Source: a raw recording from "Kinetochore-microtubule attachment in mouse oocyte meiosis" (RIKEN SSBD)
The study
The authors ask how the stability of attachments between kinetochores and spindle microtubules is controlled in space and time during meiosis I, looking at Aurora B/C kinase, PP2A-B56 phosphatase and the stretching of bivalents (paired homologous chromosomes).

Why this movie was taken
It is one recording from a set of live oocytes expressing mNeonGreen-Nsl1, PP2A-B56ε-mNeonGreen or PP2A-B56ε-mNeonGreen-Nsl1. The set mixes these conditions, and which one this oocyte had is not recorded. It was not picked for what it shows and may be uneventful. Left panel: fluorescence, a maximum projection of 17 planes 1.5 µm apart, so depth is lost; green is the fusion, magenta is H2B-mCherry (chromosomes). Right panel: transmitted light, middle plane only. Field 30 µm, 0.068 µm per pixel. 89 frames about 10 min apart, 0 to 881.7 min; the stage at the first frame is not recorded. One frame is missing and black. Whole-field jumps are probably the microscope re-centring on the chromosomes. Images are smoothed, gamma 0.8, with fixed contrast per channel; bleaching is uncorrected and a weak channel may show mostly background.

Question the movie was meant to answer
Where is the green fusion over time, and how do the chromosomes behave in an oocyte expressing it?

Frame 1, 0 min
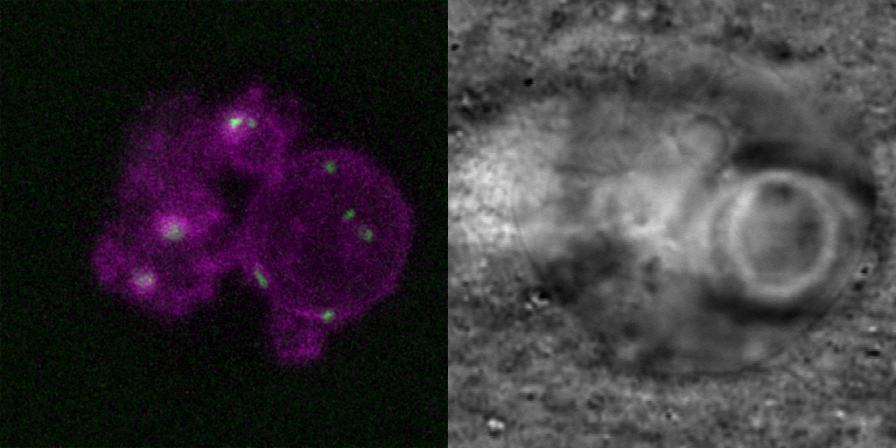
This mouse oocyte is still in prophase I, with its nucleus (the germinal vesicle) intact; a single frame cannot show whether it is arrested or already resuming meiosis. Transmitted light shows the smooth nuclear outline, about 23 µm across, within granular cytoplasm, and a large round nucleolus inside. H2B-mCherry shows chromatin wrapped around the nucleolus as a shell and spread through the neighbouring nucleoplasm as loose masses. Individual bivalents cannot be resolved, so condensation has not advanced far.

The green fusion sits in under a dozen foci, some on the nucleolar surface and others within dense H2B patches. The rest of the nucleus is dimmer than the cytoplasm, so unbound fusion is mostly kept out. A mouse oocyte has 20 bivalents, so these foci are probably clustered centromeres, the dense patches being chromocentres. That suits Nsl1, a subunit of the kinetochore's Mis12 complex, or PP2A-B56ε tethered to it; location alone cannot identify the construct.

In normal meiosis I, the nuclear envelope breaks down, chromatin condenses into bivalents, and an acentrosomal spindle captures their kinetochores. Aurora B/C destabilises attachments by phosphorylating kinetochore proteins, PP2A-B56 opposes it, and stretching of bivalents moves kinetochores away from the kinase. Excess phosphatase at kinetochores might stabilise attachments too early. The test will be whether this oocyte resumes meiosis and how its bivalents align and separate.

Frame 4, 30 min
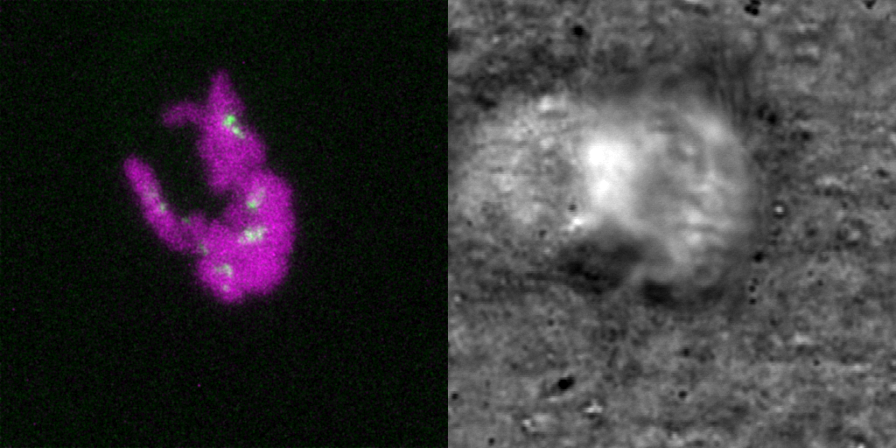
The oocyte has resumed meiosis and broken down its germinal vesicle. At 10 min the nuclear outline and nucleolus were still there, but the H2B shell had tightened from roughly 11 to 8.5 µm across, and the fusion, shut out of the nucleoplasm at the start, had filled the nucleus to above the cytoplasmic level. Nuclear import or binding of the fusion therefore changed before the barrier was lost. By 20 min the nucleolus was gone, no nuclear outline could be traced, and the diffuse nuclear fusion had almost evened out with the cytoplasm. Remnants of the envelope could go unseen, because an out-of-focus bright body lies over this region. In other oocytes, rising CDK1–cyclin B activity dismantles the lamina, nuclear pores and nucleolus, and probably does so here.

The chromatin has compacted into a thick, curved mass with protruding arms, and H2B-mCherry is much brighter as the same histone packs into less volume. Condensin probably drives this, while loss of the nucleolus lets its chromatin shell collapse. Single bivalents remain unresolved.

The fusion stays in discrete foci throughout, now in small clusters and singly along one arm, so its centromeric binding survives breakdown. No bipolar arrangement is visible yet, and microtubules are unlabelled.

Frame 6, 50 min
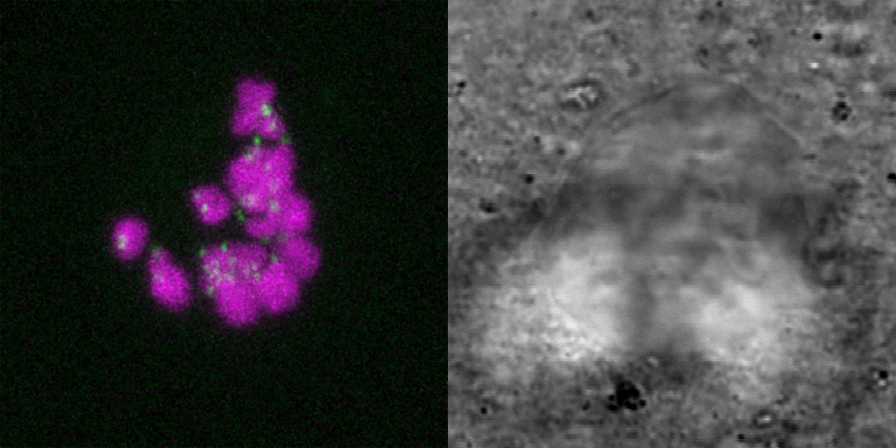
The bivalents are individualising. The continuous, armed chromatin mass has resolved within 20 min into rounded H2B bodies, with three standing apart at about 2.5 to 4 µm long and the rest touching in a curved chain. Continued condensin-driven compaction is probably shortening the chromosome arms and freeing contacts between neighbours, though overlap in the projection prevents a count of all 20.

The centromere clusters have come apart too. The fusion now marks many smaller, dimmer foci, several at bivalent edges or in the gaps between them, as expected if shared chromocentres divide into separate kinetochores. Dimming of each focus need not mean loss of the protein.

Growing microtubules may be starting to push the bivalents outward, but compaction alone could separate them. No common axis or plate is evident. A thin arc still borders part of a granule-poor zone, so some envelope or ER membrane probably remains around the former nucleus.

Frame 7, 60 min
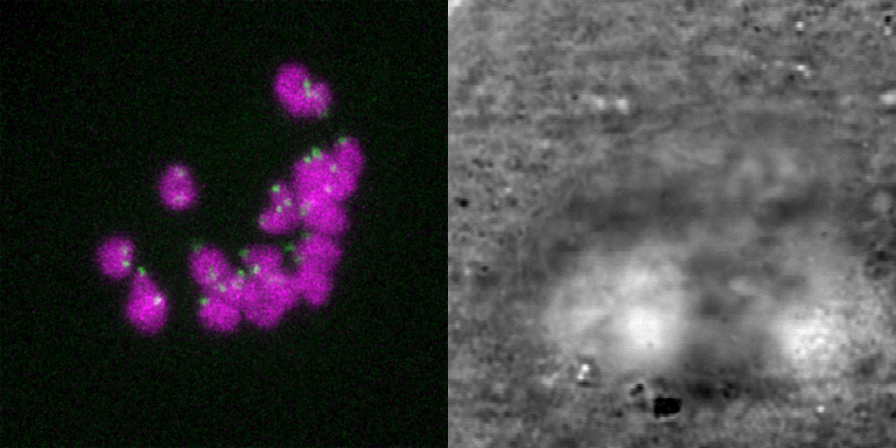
The bivalents are moving apart, opening the curved mass into a broad arc around a chromosome-free centre. The H2B-mCherry set widens from about 14 to 18 µm. One bivalent has pulled clear of the upper end of the chain, while the inner one has moved away from it. Because neighbours are separating, re-centring alone cannot explain this.

Many fusion foci lie on or just beyond the inner edge of the arc, so kinetochores there tend to face the hollow. In other mouse oocytes, a growing microtubule ball pushes bivalents outward into a belt before they align. That probably begins here, although the microtubules are unlabelled. The foci are crisper, and the free inner bivalent now carries two at opposite ends, about 1.8 µm apart, probably its homologous kinetochore pairs. This fits an early spindle interaction, but does not show stable biorientation or tension. No plate or shared axis has formed.

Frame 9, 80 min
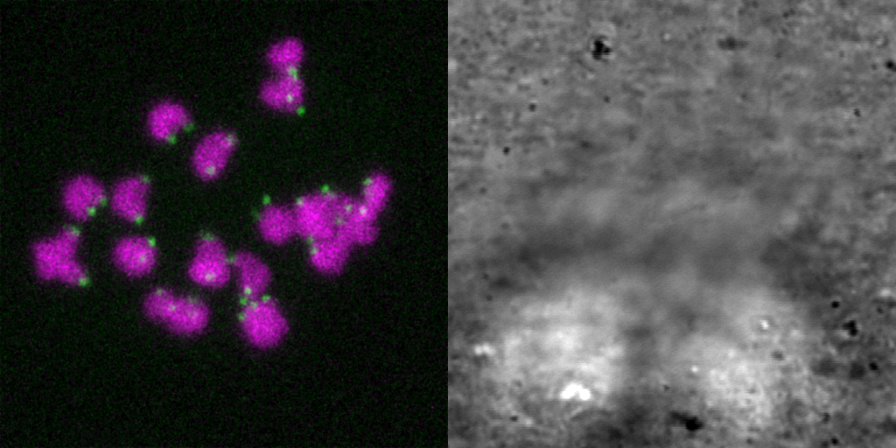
The growing spindle region is probably still pushing the bivalents outward, and the arc has broken into a loose, incomplete ring. The H2B-mCherry set widens from about 18 to 24 µm. At 70 min the arc was still a nearly continuous chain, but by 80 min a wide gap separates the lower bivalents, now mostly single or in pairs, from a cluster that remains unresolved.

Most free bivalents carry two fusion foci, as expected for one fused sister-kinetochore pair per homologue. Many foci sit at or beyond the H2B edge and face the empty centre, often both on the same side. This supports lateral or one-sided contact with an inner microtubule mass, as described in other mouse oocytes at this stage, but not biorientation.

One inner bivalent holds its foci at opposite ends, a steady 2.5 µm or so apart at 70 and 80 min. It probably came off the crowded chain after 60 min. The free bivalent measured at 60 min more likely moved outward with its neighbours and now holds both foci on its inner side, so its end-to-end orientation probably did not last; ten-minute gaps leave this identification uncertain. No plate has formed.

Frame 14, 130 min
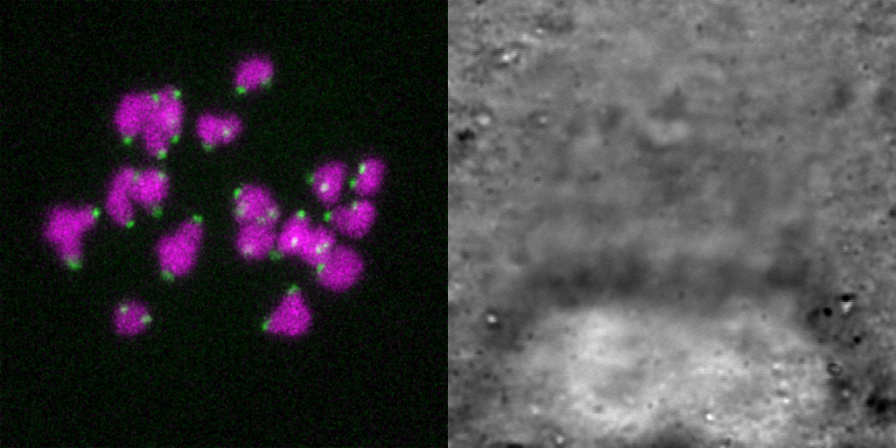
Some bivalents now appear to be pulled at both ends, while their outward spread has stopped, leaving the H2B-mCherry set about 23 µm across. A lower inner bivalent lengthens, its two fusion foci moving from about 2.8 to 4.3 µm apart over 50 min as the foci come to lie on its tapering tips. The inner bivalent whose foci stood at opposite ends at 80 min stretches sooner, from about 2.5 to 4 µm by 100 min, before overlapping its neighbours. Because the chromatin deforms as well, rotation in the projection is unlikely to explain these increases alone.

Opposing microtubule pulls probably cause this, suggesting early biorientation, although stable attachment cannot be judged without labelled microtubules. Several stretched bivalents lie along roughly the same axis, an early hint of spindle polarity. Others still hold both foci on one side. The crowded cluster has partly resolved, but no plate has formed, so bivalents are engaging unevenly.

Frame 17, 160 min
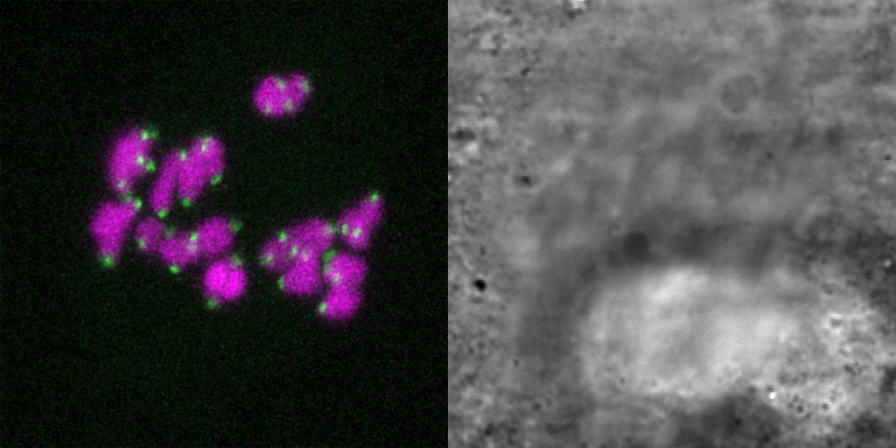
The bivalents are beginning to gather inward and share an axis, probably because the microtubule ball is becoming bipolar. The H2B-mCherry set narrows steadily from about 23 to 20 µm, reversing the earlier outward spread, and most scattered single bivalents have joined two groups on either side of the gap. More of them are now elongated along similar diagonals: two neighbours in the left group hold foci about 4 µm apart at opposite ends, and others in that group are tilted the same way. The two groups lie in a loose, curved band roughly across that axis, as expected for a forming plate.

Opposing pulls on homologous kinetochores could both stretch and recruit bivalents. Two others remain well off the band, rounder and overlapping, so congression is uneven; overlap also obscures focus pairing in the right group. The fusion persists on stretched and less stretched bivalents alike, so its presence alone does not distinguish their attachment states.

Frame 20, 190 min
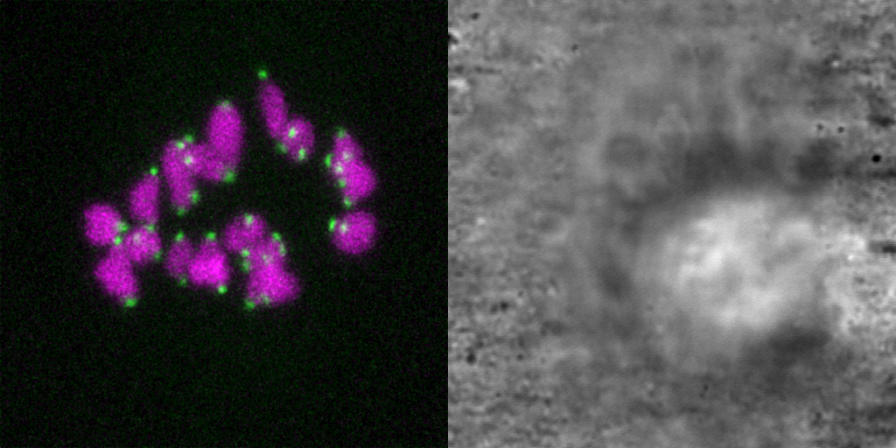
The bivalents are being recruited unevenly and have not formed a plate. The H2B-mCherry set stays about 20 µm across, so the inward gathering has paused, and the two loose groups have rearranged into an irregular ring around an empty centre. The 160 min note probably read a plate too early. This suits the prometaphase belt of other mouse oocytes, with bivalents around the outside of the spindle, here perhaps seen obliquely.

The two outlying bivalents separated by 170 min. The slimmer one then lengthened, its fusion foci going from about 3.2 to 4.3 µm apart by 180 min, with a focus now pulled to a tip beyond the bulk chromatin. It has since drawn close to the ring, probably because opposing microtubule pulls biorient it while it congresses. The rounder one approached the left group, where crowding hides its identity.

Other round bivalents, at both sides of the ring, still carry both foci facing inward, so biorientation remains incomplete.

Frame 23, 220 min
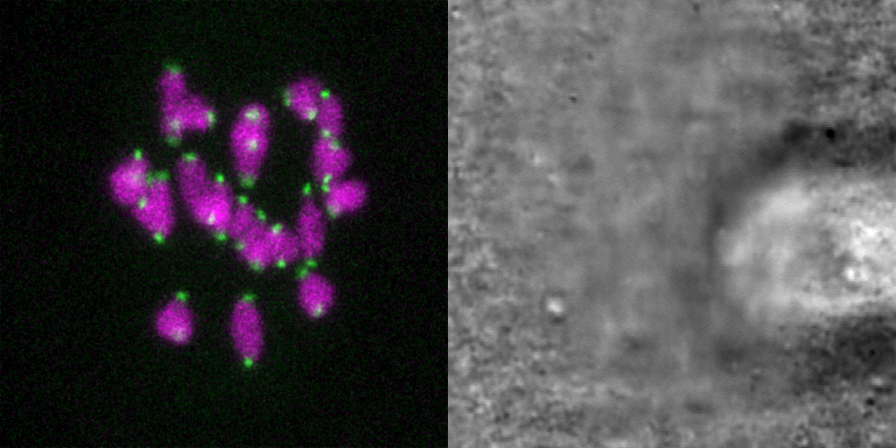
The spindle is probably now bipolar enough to pull most bivalents along one axis, though it has not gathered them into a plate. By 200 min the ring has given way to roughly parallel, elongated bivalents, many with fusion foci at opposite ends. Several of these span about 5 µm, longer than the 4.3 µm of the earlier stretched outlier, so opposing pulls on homologous kinetochores have probably strengthened and spread. The 190 min belt was therefore a brief stage.

Alignment along the axis lags behind orientation. The H2B-mCherry set narrows across that axis from about 20 to 17 µm but lengthens along it from 16 to 20 µm. A rounder bivalent leaves the left group, with a sharp focus toward the others and a more diffuse one at its far edge, about 2.7 µm apart; a longer, stretched bivalent with foci at both tips also separates on that side. Foci at both ends therefore do not guarantee a central position: poleward forces may be unbalanced, or attachments still changing.

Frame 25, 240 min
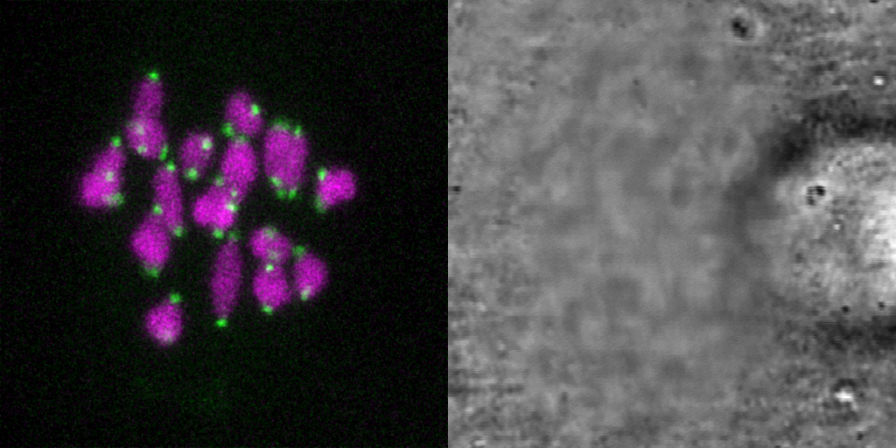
Opposing forces are probably drawing an outlying, stretched bivalent inward, so its displacement at 220 min was a correctable stage of congression. Its fusion foci move from about 4.4 to 5.1 and then 5.9 µm apart, while its body travels roughly 3 µm toward the central group with its inner kinetochore leading. A net pull toward the far pole would explain this, the trailing kinetochore resisting and stretching the chromatin. The rounder outlier beside it stays behind, its two foci a steady 2.7 µm or so apart at opposite ends. It is probably under weaker tension, or tilted in depth, rather than held on one side only.

The bivalents are also redistributing: the set shortens along the stretch axis from about 20 to 18.5 µm and widens slightly across it, as the hollow between the upper bivalents fills. There, a broad H2B body carries several foci at both ends, probably overlapping, co-aligned bivalents. Another bivalent at the margin still holds both foci on its inner side. Biorientation and congression therefore remain asynchronous, and no plate has formed.

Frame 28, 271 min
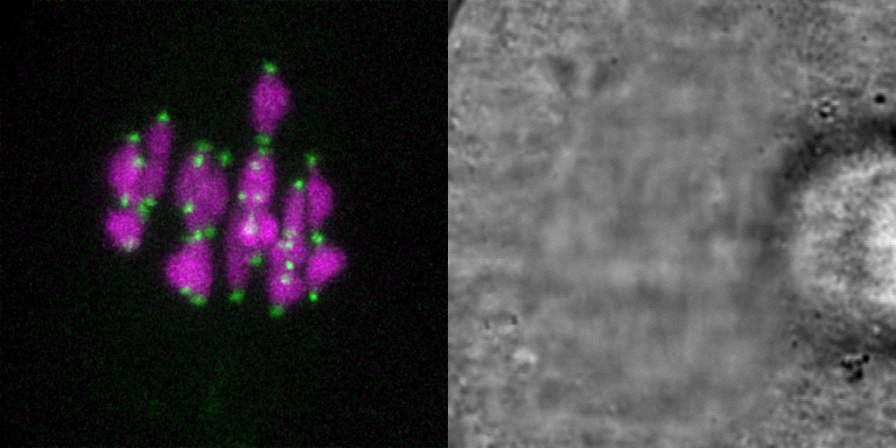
The spindle axis is probably now well established: nearly all elongated bivalents lie parallel, with fusion foci at opposite tips, and forces along it are tightening the set. The H2B-mCherry set shortens along the axis from about 18 to 16.5 µm, mostly by 250 min, and narrows from 18.5 to 16.5 µm.

The rounder outlier nearly reaches the group by 250 min, its end foci moving only from about 2.7 to 3.3 µm apart, and later probably overlaps a neighbour. Its lagging at 220–240 min was therefore also correctable. Because it held foci at both ends throughout, a shift in the balance of pulls explains its return at least as well as gain of a second attachment.

Another bivalent does the reverse, moving out toward the opposite pole by 271 min, although its foci span about 5 µm. Stretching again does not ensure balanced, central positioning. At one margin, a rounder bivalent keeps both foci near its inner edge, but aligned along the axis, with chromatin bulging outward, so one-sided foci need not rule out biorientation. Excluding the new outlier, the set still spans about 13 µm in staggered tiers, not a plate.

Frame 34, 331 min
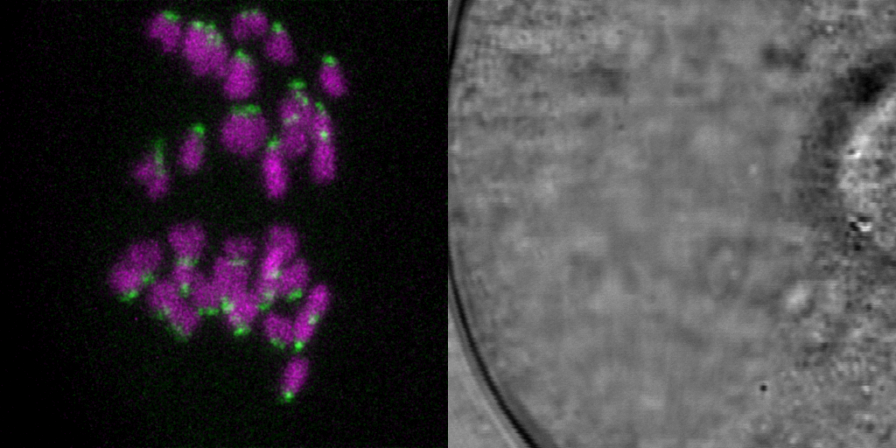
Homologous chromosomes have separated: the oocyte has entered anaphase I between 321 and 331 min. Before this, the outlying bivalent rejoined its neighbours between about 281 and 291 min, which brought the H2B-mCherry set from about 16.5 to 13–15 µm along the spindle axis. The set stayed near that length up to 321 min, with the bivalents still staggered rather than in a flat plate, so no final compaction heralded anaphase. One frame later, shorter chromosomes occupy two sets, most with fusion foci at their poleward tips, as expected when kinetochores lead. Separase has probably cleaved arm cohesin.

Anaphase began about 5 h after nuclear breakdown, earlier than the roughly 7–9 h common in mouse oocytes, and than the 7.5 h of one sibling oocyte from this set. Kinetochores may have satisfied the spindle checkpoint early through prematurely stable attachments, but the construct is unknown.

Segregation is ragged. The set nearer the field edge spreads over about 13 µm, and two small chromosomes trail. One carries a streaked focus, perhaps a stretched, merotelic kinetochore or movement during the z-stack.

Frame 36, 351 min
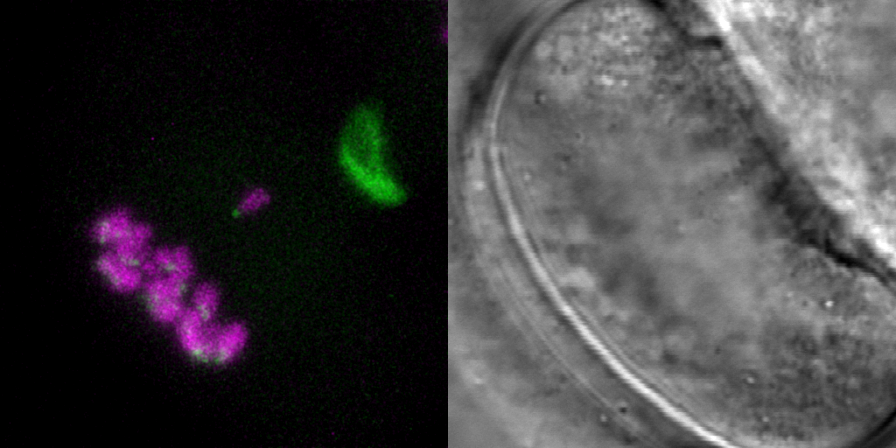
The oocyte is completing homologue segregation and starting cytokinesis. Between 331 and 341 min the H2B-mCherry sets go from roughly 14 to 23 µm apart; by 351 min the set farther from the cortex has almost left the field. The other flattens into a band beneath the cortex, about 14 µm wide. A new diagonal boundary now walls off this set, probably the cleavage furrow. It lies unusually deep, about 15 µm from the cortex, so the polar body may be large, perhaps because the spindle was still far from the cortex at anaphase; blunting spindle movement after anaphase onset gives deep furrows in other mouse oocytes [PMC7341875].

The fusion has gained a new site: patches between the sets at 341 min condense into a bright, 7 µm crescent at the boundary, probably the compacting midzone becoming a midbody. Kinetochore foci dim meanwhile. In somatic cells PP2A-B56 acts with the kinesin KIF4A at the anaphase central spindle [PMC7108865], and a sibling oocyte whose fusion marks kinetochores brightly shows no midzone signal. This favours, without proving, a B56-containing construct.

One chromosome still lags, its focus facing the cortical set; at 341 min a midzone chromosome pointed the opposite way, so they may differ.

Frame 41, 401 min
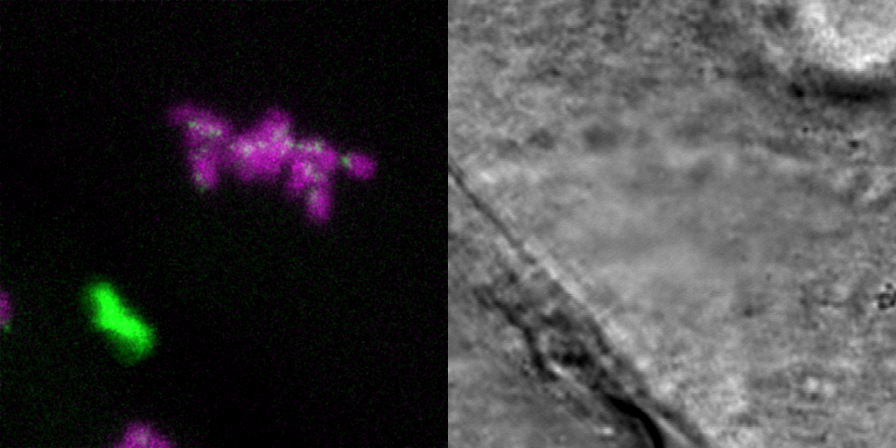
The oocyte has largely partitioned itself, and the set retained on the egg side is probably entering meiosis II. Between the egg and the unusually large polar body, the single deep boundary resolves by 361 min into facing membranes with a cleft, supporting a furrow. Whether a cytoplasmic bridge persists is unclear. The fusion-rich midzone brightens and changes from a crescent to a compact rod about 6 µm long, as expected for a maturing midbody.

The egg's chromosomes first pack into a dense bar, about 9 µm long at 391 min, then spread into an irregular, 14 µm row by 401 min with sharper fusion foci. No nucleus reforms; rising CDK1 activity and a new spindle probably rearrange them, although rotation could contribute.

Polar-body chromosomes instead disperse, from a band into curved strands, a partial ring, then scattered groups, some beside the midbody. Their spindle has probably lost its organisation. The former laggard is no longer identifiable, so its fate remains unknown.

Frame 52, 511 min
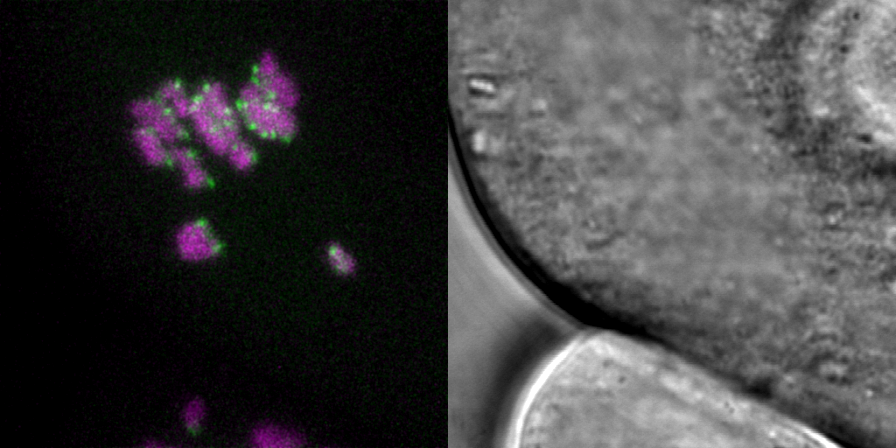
The egg has entered prometaphase II and is gathering scattered dyads (pairs of sister chromatids) onto a probable new spindle. By 421 min the row had broken into separate H2B bodies across nearly the whole field, so dispersal was not special to the polar body, as the 401 min note implied. The polar-body chromosomes also stay condensed and keep fusion foci.

By 441 min the egg's dyads form a compact group plus about five stragglers. The stragglers string out toward the group, most joining it by 491 min, when many dyads lie parallel. The main set is now about 11 µm across, with two outliers in view. The rounder outlier keeps two foci on one side, at 491 min facing the group. Sister kinetochores sit at one end of telocentric mouse chromosomes, so this suggests one-sided attachment, though it may simply be unattached.

The fusion is also spreading onto the chromosome arms. Its signal across the chromatin roughly triples between 401 and 511 min while H2B-mCherry hardly changes, so dye overlap is not the cause. In somatic cells CDK1 activity promotes PP2A-B56 binding to the chromosomal scaffold RepoMan [PMC4703885], a possible route if this is a B56 fusion. The midbody fusion dims and broadens through 491 min while kinetochore foci stay sharp, suggesting disassembly rather than bleaching alone. It is now out of view.

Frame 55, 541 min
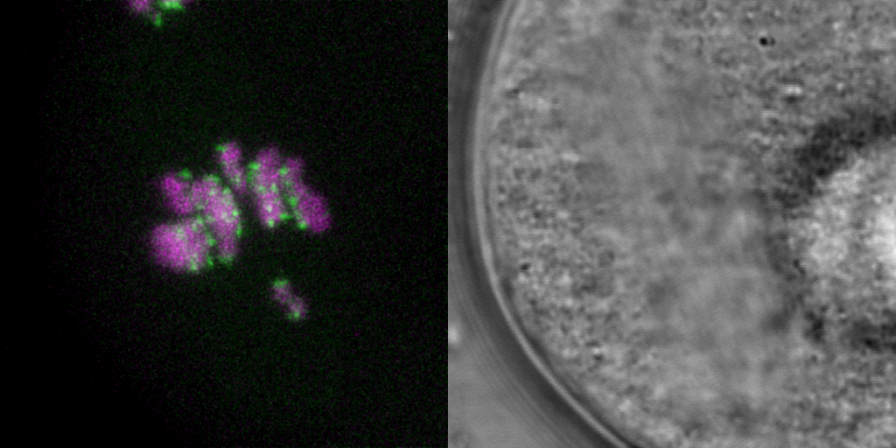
The egg is still drawing stray dyads toward its probable meiosis II spindle. The rounder outlier reaches the main set by 521 min, after its fusion foci had faced that way, which favours attachment over the unattached alternative; kinetochores probably led it along microtubules. It can no longer be followed individually, but a broad H2B body at that margin still keeps its clearest foci on the inner and lower edges, so biorientation is not shown.

The smaller outlier closes its gap to the set from about 8 to 3 µm, mostly by 531 min, then stalls. Its thin, weakly H2B-labelled body carries fusion foci at both ends, a steady 2.2–2.3 µm apart, probably sister kinetochores under opposing pull. Two prematurely separated chromatids are also possible.

The main set, about 12 µm across, holds roughly parallel dyads in staggered groups, not a plate. Another H2B body with several foci appears about 13 µm from it as the field shifts, so the egg holds chromosomes beyond the earlier view.

